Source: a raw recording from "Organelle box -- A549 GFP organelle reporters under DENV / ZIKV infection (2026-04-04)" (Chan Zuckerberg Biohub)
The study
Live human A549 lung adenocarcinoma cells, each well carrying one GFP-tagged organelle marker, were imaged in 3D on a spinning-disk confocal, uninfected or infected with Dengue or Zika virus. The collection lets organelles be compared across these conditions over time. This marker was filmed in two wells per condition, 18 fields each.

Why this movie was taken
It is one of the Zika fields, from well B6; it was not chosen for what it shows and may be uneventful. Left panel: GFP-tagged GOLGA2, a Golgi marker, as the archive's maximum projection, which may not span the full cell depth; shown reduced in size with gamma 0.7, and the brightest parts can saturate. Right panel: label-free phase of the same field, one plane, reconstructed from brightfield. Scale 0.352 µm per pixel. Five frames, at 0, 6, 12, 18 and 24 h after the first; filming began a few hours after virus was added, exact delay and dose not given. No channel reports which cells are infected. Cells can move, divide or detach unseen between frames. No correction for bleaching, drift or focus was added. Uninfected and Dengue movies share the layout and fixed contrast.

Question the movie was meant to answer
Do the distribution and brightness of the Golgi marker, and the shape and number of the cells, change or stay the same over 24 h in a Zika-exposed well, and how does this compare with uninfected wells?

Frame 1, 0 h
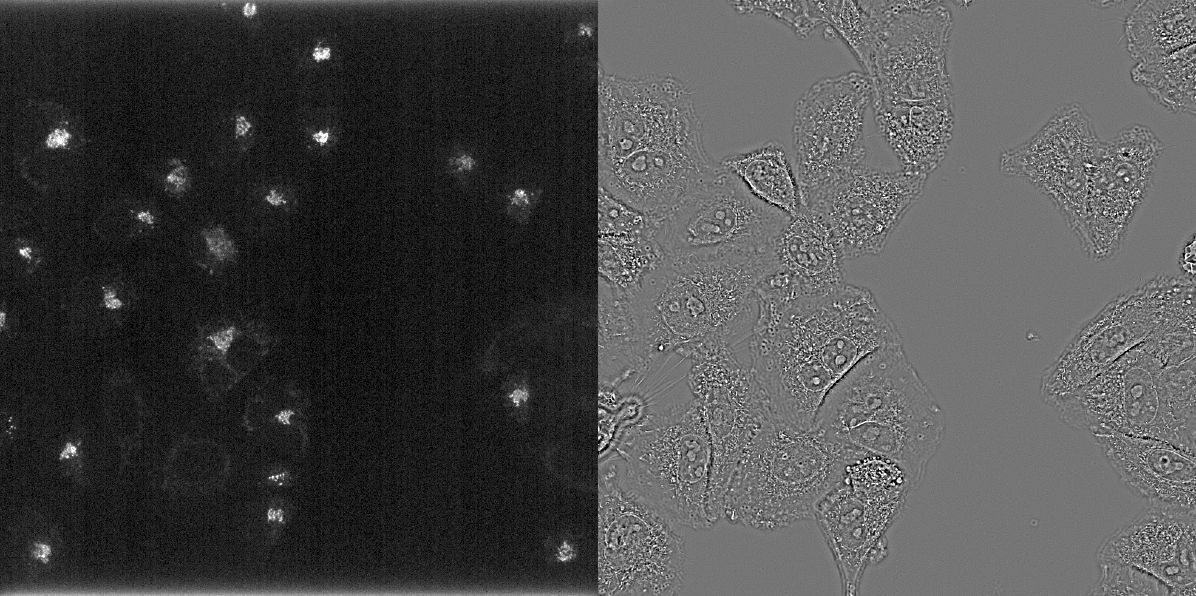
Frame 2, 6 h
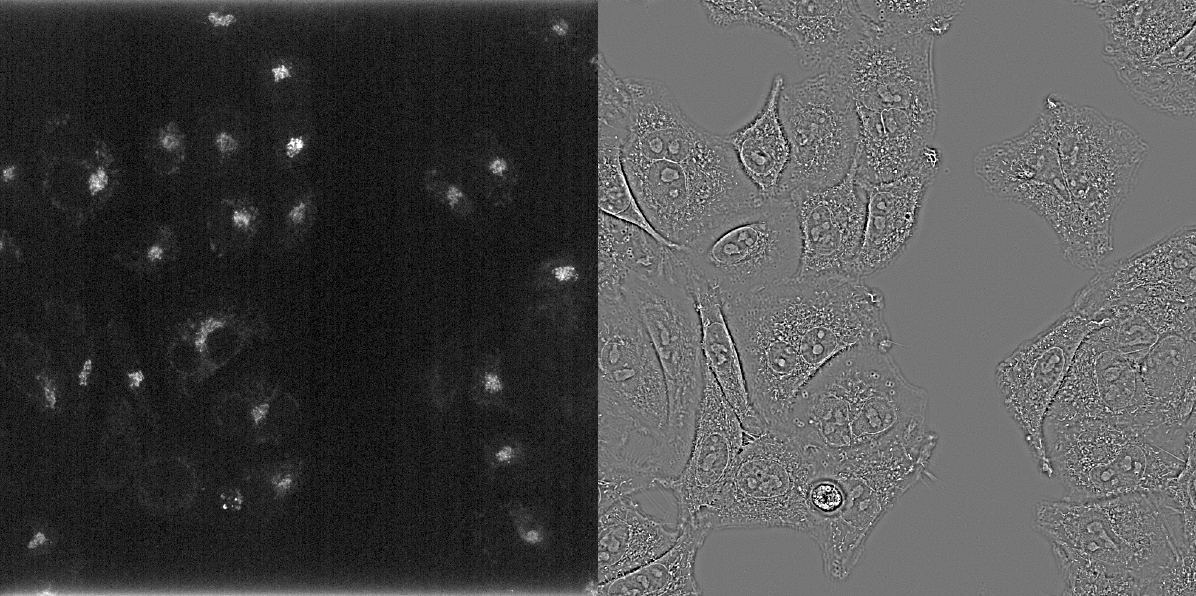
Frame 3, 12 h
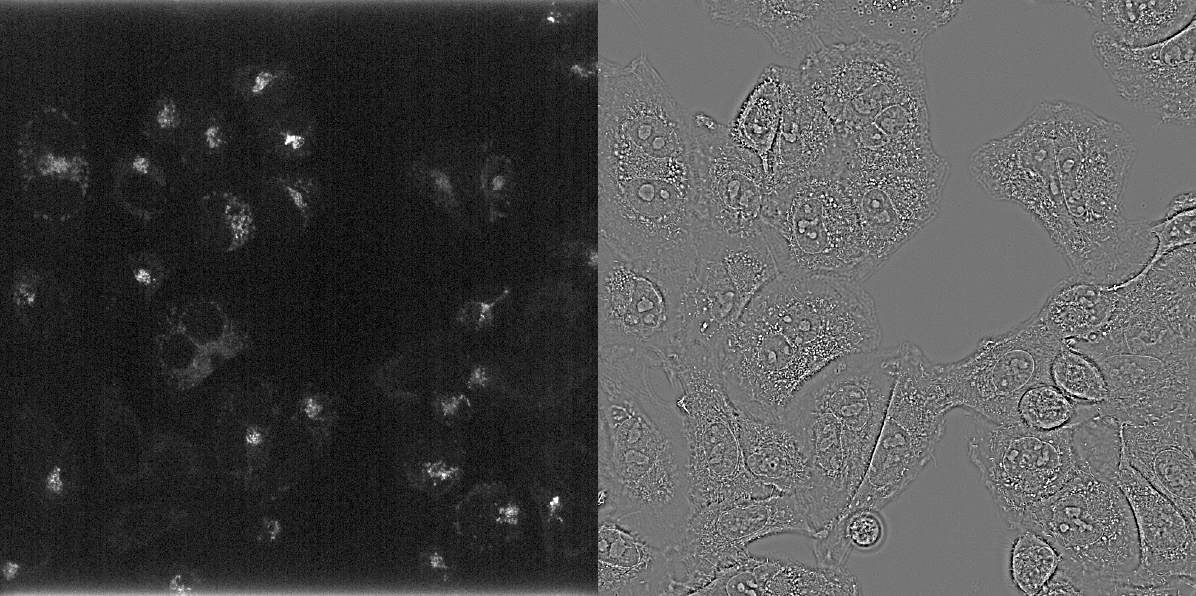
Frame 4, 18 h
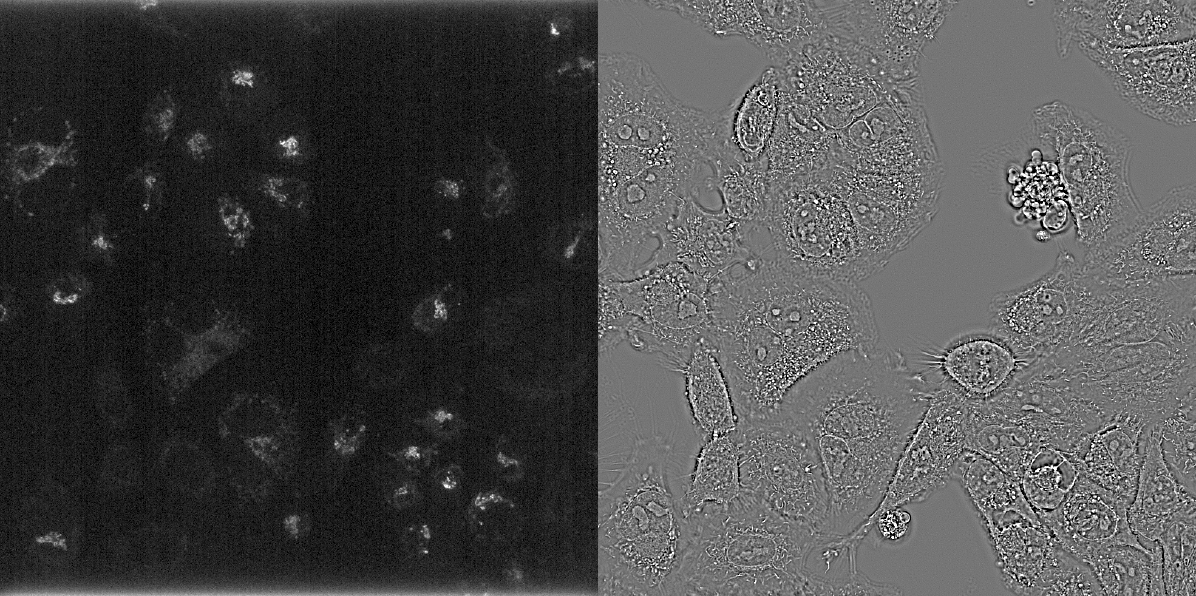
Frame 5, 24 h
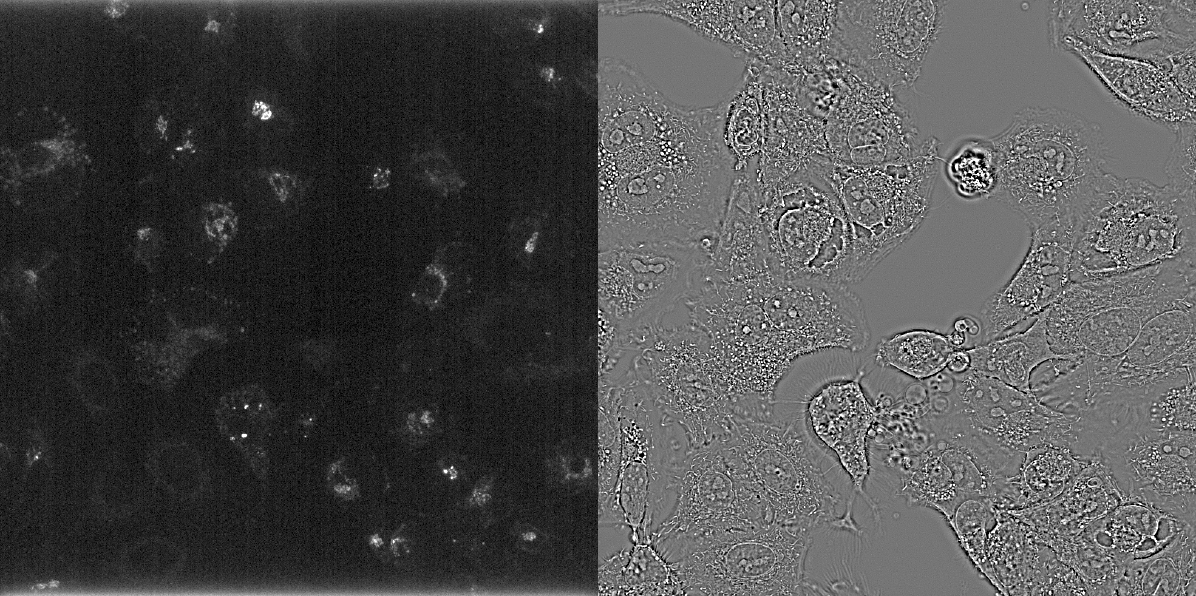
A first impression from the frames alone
Golgi forms a ring around a granular zone between two nuclei. A compact Golgi at 0 to 6 h spreads between the nuclei at 12 h, outlines an open zone at 18 h and loosens at 24 h. The zone is not one of the nuclei in phase, so it could be a viral replication centre that pushes the Golgi outward, as described for Zika in astrocytoma cells. It could also be a clustered centrosome region of a binucleate cell. The geometry is visible; its identity is inference.

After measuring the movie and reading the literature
Golgi opens into a ring in Zika wells
In one two-nucleus lung cell in a Zika well the Golgi moved between the nuclei and for one frame (18 h) formed a closed ring around a granular patch; late Golgi rings were scored 8 times in two of three Zika fields and never in three uninfected fields, but nothing shows which cells were infected.

Nothing in this film reports infection, viral material or the centrosome, so what fills the ring is untested. I looked for an uninfected cell with two nuclei and a clear Golgi and found none that could serve as a control.

What is seen concerns one A549 cell with two nuclei at the edge of a Zika-well field. Its Golgi is compact at 0 and 6 h, lies between the nuclei at 12 h, and at 18 h is a closed ring around a finely granular zone that is not a nucleus. The hole is 34 to 42 µm² whatever the smoothing, with rims at 42 to 44, interior 17.7 and nuclei about 12.6. At 24 h the ring is looser and no longer closes in the same scan, so the fully closed ring is one frame of five. The half-signal area grows from 38 to 150 µm² while total signal falls by about a quarter. The nuclei go from about 12 to 19 µm apart, already by 12 h. A maximum projection could join Golgi pieces at different depths, and cannot tell ring from shell.

Across three Zika and three uninfected movies, 8 strict rings were scored among 234 Golgi peaks at 18 to 24 h in Zika fields and 0 among 285 in uninfected fields. They came from two of three Zika fields, covering both wells; the third had none. Blinding was imperfect, cells are not independent, and looser candidates differ weakly (5 against 1, p = 0.095). Pasted rings were recovered in 30 to 80% of trials in uninfected frames. Golgi brightness also falls more in Zika fields, so general loosening may help to make holes.

The best explanation, about 55%, is Golgi on the surface of a viral replication compartment at the centrosome. PMC8699624 reports this arrangement with GM130 in fixed Zika-infected astrocytoma cells, and Zika vesicles cluster at the same centre in A549. The main rival is an ordinary centrosomal region between paired nuclei. That the zone pushes the nuclei or the Golgi is not shown: the nuclei part before the ring is seen, and a ringless binucleate cell in the same field also drifted from 12 to 16 µm and dispersed its Golgi.

What is left as new is a live A549 sequence of a known arrangement and, in one cell, nuclei coming apart. Staining double-stranded RNA or NS3 with pericentrin in ringed and uninfected binucleate cells would decide it.

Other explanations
1. Centrosome-centred Golgi of a binucleate cell, no viral compartment: about 22%. FOR: Golgi and nuclei shift together by 12 h; no usable uninfected binucleate cell excludes it. AGAINST: rings also in mononucleate-looking cells of Zika wells.
2. General Golgi loosening (stress, unlinking, damage) with a chance hole: about 15%. FOR: median Golgi peak falls from 115 to 59 in this field and 117 to 59 in B3, against 132 to 106, 145 to 110 and 124 to 102 uninfected (the other B6 field 108 to 82); cells die; diffuse GM130 is reported in Dengue and Zika infection. Dimmer, looser Golgi also makes holes easier to form. AGAINST: a continuous rim at 18 h.
3. Cell-cycle spread around a nucleus: about 5% (abstract). AGAINST: the zone is not a nucleus.
4. Vacuole, hidden nucleus or projection effect: about 3% for this cell. AGAINST: no smooth edge or nucleolus. Another Zika-field cell with Golgi holes has vacuole-like bodies at 24 h, so this may explain some other rings.

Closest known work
NEAREST: PMC8699624 (opened). Zika in SNB19 astrocytoma cells, GM130 stain at 24 h: Golgi goes from one unit to a dispersed form on the viroplasm surface and/or core, centrosome in the core, nucleus bean-shaped. Captions of Fig. 3g' and 4a say they show this (figures not viewed). Same marker, geometry and time range; differs in being fixed, another cell type, virus-stained, with no binucleate case in passages read. LEFT AS NEW: a live A549 sequence, and two nuclei coming apart, in one cell.
PMC13517270 (passages): repeats Golgi on surface and/or core; NS3 alone gives a similar structure.
PMC13288479 (passages): Zika vesicles cluster at the MTOC in A549, vimentin cage; no Golgi ring in passages read.
PMC10754076 (passages): live ER converging in a perinuclear compartment.
PMC8648732 (passages): GM130 expansion or diffusion in Dengue and Zika.
PMC7290758 (passages): cell-cycle Golgi spread.
PMC8435300 (not opened; abstract): Golgi barely visible by EM in Zika-infected glioblastoma cells.

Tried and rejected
Nuclear separation as a specific sign: weakened. Another binucleate cell in the main field, ringless, also went 12.2, 15.4, 13.2, 15.9 µm over frames 1 to 4 (hand-read), a smaller change than 12 to 19 µm. Third full-size nucleus: rejected. Raw hole counts, 31 Zika against 12 uninfected in frames 3 to 5: not used, as many are noise, nuclear rims or edge glow. Ring persisting to 24 h: not supported by the scan, and the finder in a check did not flag this cell at 24 h. Uninfected binucleate control: not found in usable form. Large B3 ring at 18 h: gone or rearranged by 24 h.

